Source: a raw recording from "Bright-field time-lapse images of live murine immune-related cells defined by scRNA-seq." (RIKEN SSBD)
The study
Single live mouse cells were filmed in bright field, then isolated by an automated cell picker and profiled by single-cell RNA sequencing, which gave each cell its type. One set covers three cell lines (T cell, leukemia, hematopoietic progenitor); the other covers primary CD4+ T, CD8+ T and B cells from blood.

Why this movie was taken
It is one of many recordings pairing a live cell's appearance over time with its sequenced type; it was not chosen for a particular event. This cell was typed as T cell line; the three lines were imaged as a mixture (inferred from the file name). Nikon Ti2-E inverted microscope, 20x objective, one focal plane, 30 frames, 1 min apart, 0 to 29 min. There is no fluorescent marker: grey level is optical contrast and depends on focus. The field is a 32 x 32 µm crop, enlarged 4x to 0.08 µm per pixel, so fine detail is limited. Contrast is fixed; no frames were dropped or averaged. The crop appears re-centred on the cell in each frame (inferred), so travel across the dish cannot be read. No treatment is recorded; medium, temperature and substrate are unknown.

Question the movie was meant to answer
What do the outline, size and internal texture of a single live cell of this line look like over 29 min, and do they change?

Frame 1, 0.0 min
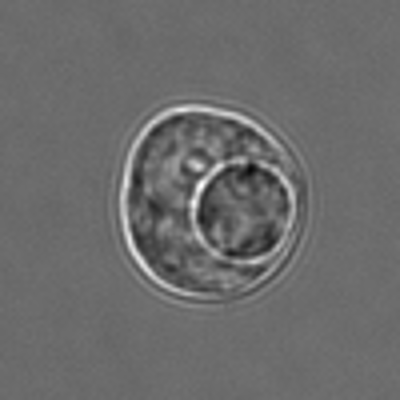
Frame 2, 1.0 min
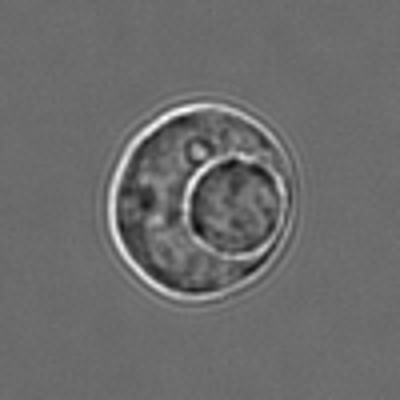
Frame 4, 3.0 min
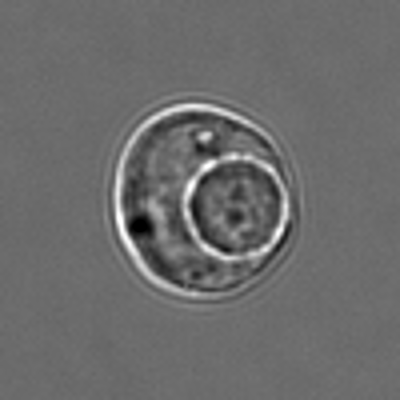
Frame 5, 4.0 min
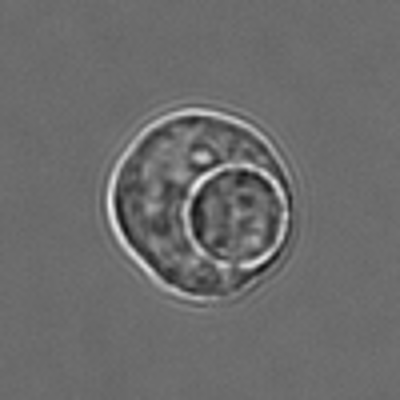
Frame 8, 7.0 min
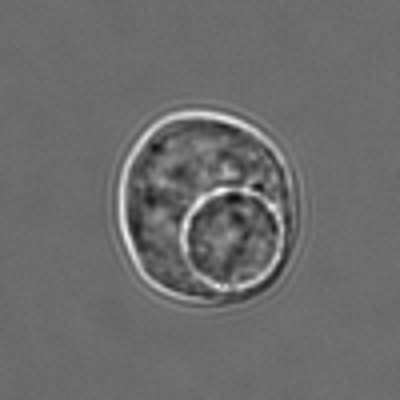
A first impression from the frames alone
A stiff, sharply rimmed body, optically like a smaller cell inside or attached to the cell. In all 30 frames the body stays nearly round at about 8 µm while the outline around it flattens, corners and dips. Its edge keeps the same polarity as the cell's own border, bright outside and dark inside, and I see no inversion even as the rim thickens and thins. A watery vacuole would be expected to give the opposite edge sign at the same focus, so the contrast suggests material denser than the cytoplasm: an engulfed or attached small cell, an apoptotic body, or an unusually distinct nucleus. This matters because a captured partner could add its transcripts to the single-cell profile. It could also be an attached cell seen in projection.

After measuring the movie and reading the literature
Round body in one cell: probably a vacuole
In one of six filmed cells, a very round 8 µm body persists for half an hour; its cell-like edge does not prove it is dense, and modelling plus a bright granule on its rim favour, without proving, a large watery bubble inside the cell rather than a swallowed or attached cell.

The tests that would decide what this body is, a focal stack, a DNA and membrane stain and the cell's sequencing record, are not available. What follows concerns one cell.

One of six cells examined contains, in projection, a sharply bounded round body in all 30 frames. It is 7.8-8.2 µm across and stays nearly circular while the host outline dents. Its edge is bright outside and dark inside, like the cell's own border, with similar contrast and the same 0.52 µm width. The first reader's description is right.

The inference from edge sign to dense material is not. A watery sphere shows the opposite sign only if it shares the cell's mid-height. Simulated off-centre in height, it gives the same double edge. That much is shown, within the model.

What the body is remains inferred. I favour a large fluid vacuole, about 65%. The measured radial profile fits a watery sphere best (0.96-0.975), a solid dense sphere nearly as well (up to 0.955) and a cell lying in a fluid gap worst (0.77-0.90). A bright granule follows the rim over about frames 20-27; in the simulations an equatorial dense granule is bright against a watery body and dark against a solid dense one. The internal pattern does not persist (0.36 against 0.70 in host cytoplasm).

Several results cut against confidence. With a lower assumed cell index, bodies differing from cytoplasm by only 0.01 also pass, which lets a nucleus back in (about 10%). Fluid-gap engulfed cells pass the edge criteria often, some with a bright granule, and they dominate the few passes at a wider condenser aperture. The granule scores weakly in an automatic test, partly because the display clips it, and its index and height are assumed. Lost texture can also come from tumbling: a progenitor cell does the same. An engulfed or dense body therefore keeps about 18%. A rigid attached cell would blur, since it must lie about 11 µm away in height.

The frames are single, unaveraged images; cropping, re-centring and enlargement cannot create a circle that moves inside the cell, though they limit rim detail. None of five other cells, three of them T-line, shows one.

The record has no paper text and no paper was found. The nearest opened work is on giant single vacuoles in suspended epithelial cells with disrupted actin (PMC11542918); macropinosomes up to 10 µm and macropinocytosis in T cells are also known (PMC9630563). What is new is only one untreated-as-recorded T-line example. The cause of a vacuole, and any doublet in the sequencing, are untested.

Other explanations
1. Engulfed cell, corpse or dense apoptotic body: about 18%. For: solid dense spheres fit the profile nearly as well (up to 0.955); gap models pass edge criteria and some give a bright granule. Against: a solid dense body gives a dark equatorial granule; gap models fit the full profile worst (0.77-0.90); no persistent internal texture.
2. Unusually distinct nucleus: about 10%. For: no other nucleus is resolved; 0.01 below cytoplasm passes when cell index is 1.36 (0.935-0.941) and would also give a bright granule. Against: no passing fit at cell index 1.37 or 1.38; 0 of 5 other cells show such a rim; texture does not persist.
3. Attached cell above or below: about 3%. Rigid spheres offset by 2-3 µm lie about 11 µm apart in height and the simulated partner blurs, but both observed rims are 0.52 µm wide. A partner deeply indenting the host is not excluded.
4. Lipid droplet, gas bubble or other: about 3%. Not simulated; judged from the near-neutral interior (-4 to -19 grey).
5. Data-handling artefact: about 1%. No averaging; single frames. Re-centring, bicubic enlargement and fixed contrast cannot make an 8 µm circle that moves within the cell in 30 differing frames, though enlargement limits rim detail and display clips the granule.

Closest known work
Nearest opened paper: PMC11542918 (passages read), giant unilocular vacuoles in suspended MCF-10A and primary mammary epithelial cells. Same: one giant fluid vacuole in a suspended cell, shown by DIC and bright field. Differs: needs actin disruption, epithelial, and the authors report cell types from other tissues did not show it. PMC9630563 (passages): review; macropinosomes 0.2-10 µm, macropinocytosis in T cells. Same size range and lineage; no stable single 8 µm vacuole in the passages read. PMC4329815 (passages): large phase-lucent vacuoles from coalescing macropinosomes; induced and usually multiple. PMC7822940 (passages): entotic vacuoles containing cells in epithelial cancer lines; bears on the engulfed rival. PMC7495748 (search opening only): signet-ring large B-cell lymphoma with vacuolated cells in fixed tissue. What is left as new: only one unstained 29-min example in a mouse T line with no recorded treatment; its identity is unproven.

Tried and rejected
Rim polarity as proof of high density: rejected by simulation. My earlier statement that bodies near cytoplasmic index are excluded: withdrawn, since it held at a cell index of 1.37 and 1.38 but failed at 1.36. My earlier statement that a fluid-gap engulfed cell gives a dark granule when the rim is bright: withdrawn as general, since several gap fits give a bright granule. Focus-jitter covariation of body and cell edges: rho -0.16, p 0.40, uninformative. Automatic rim-granule score: weak and hit by saturation. Rotational texture match: no lag dependence. plate6_8 ring hit was its own outline. Frame 25 gap was an outline mis-pick. The last conditions of the a check scan (aperture 0.15: dense and gap models) were cut by the time limit.

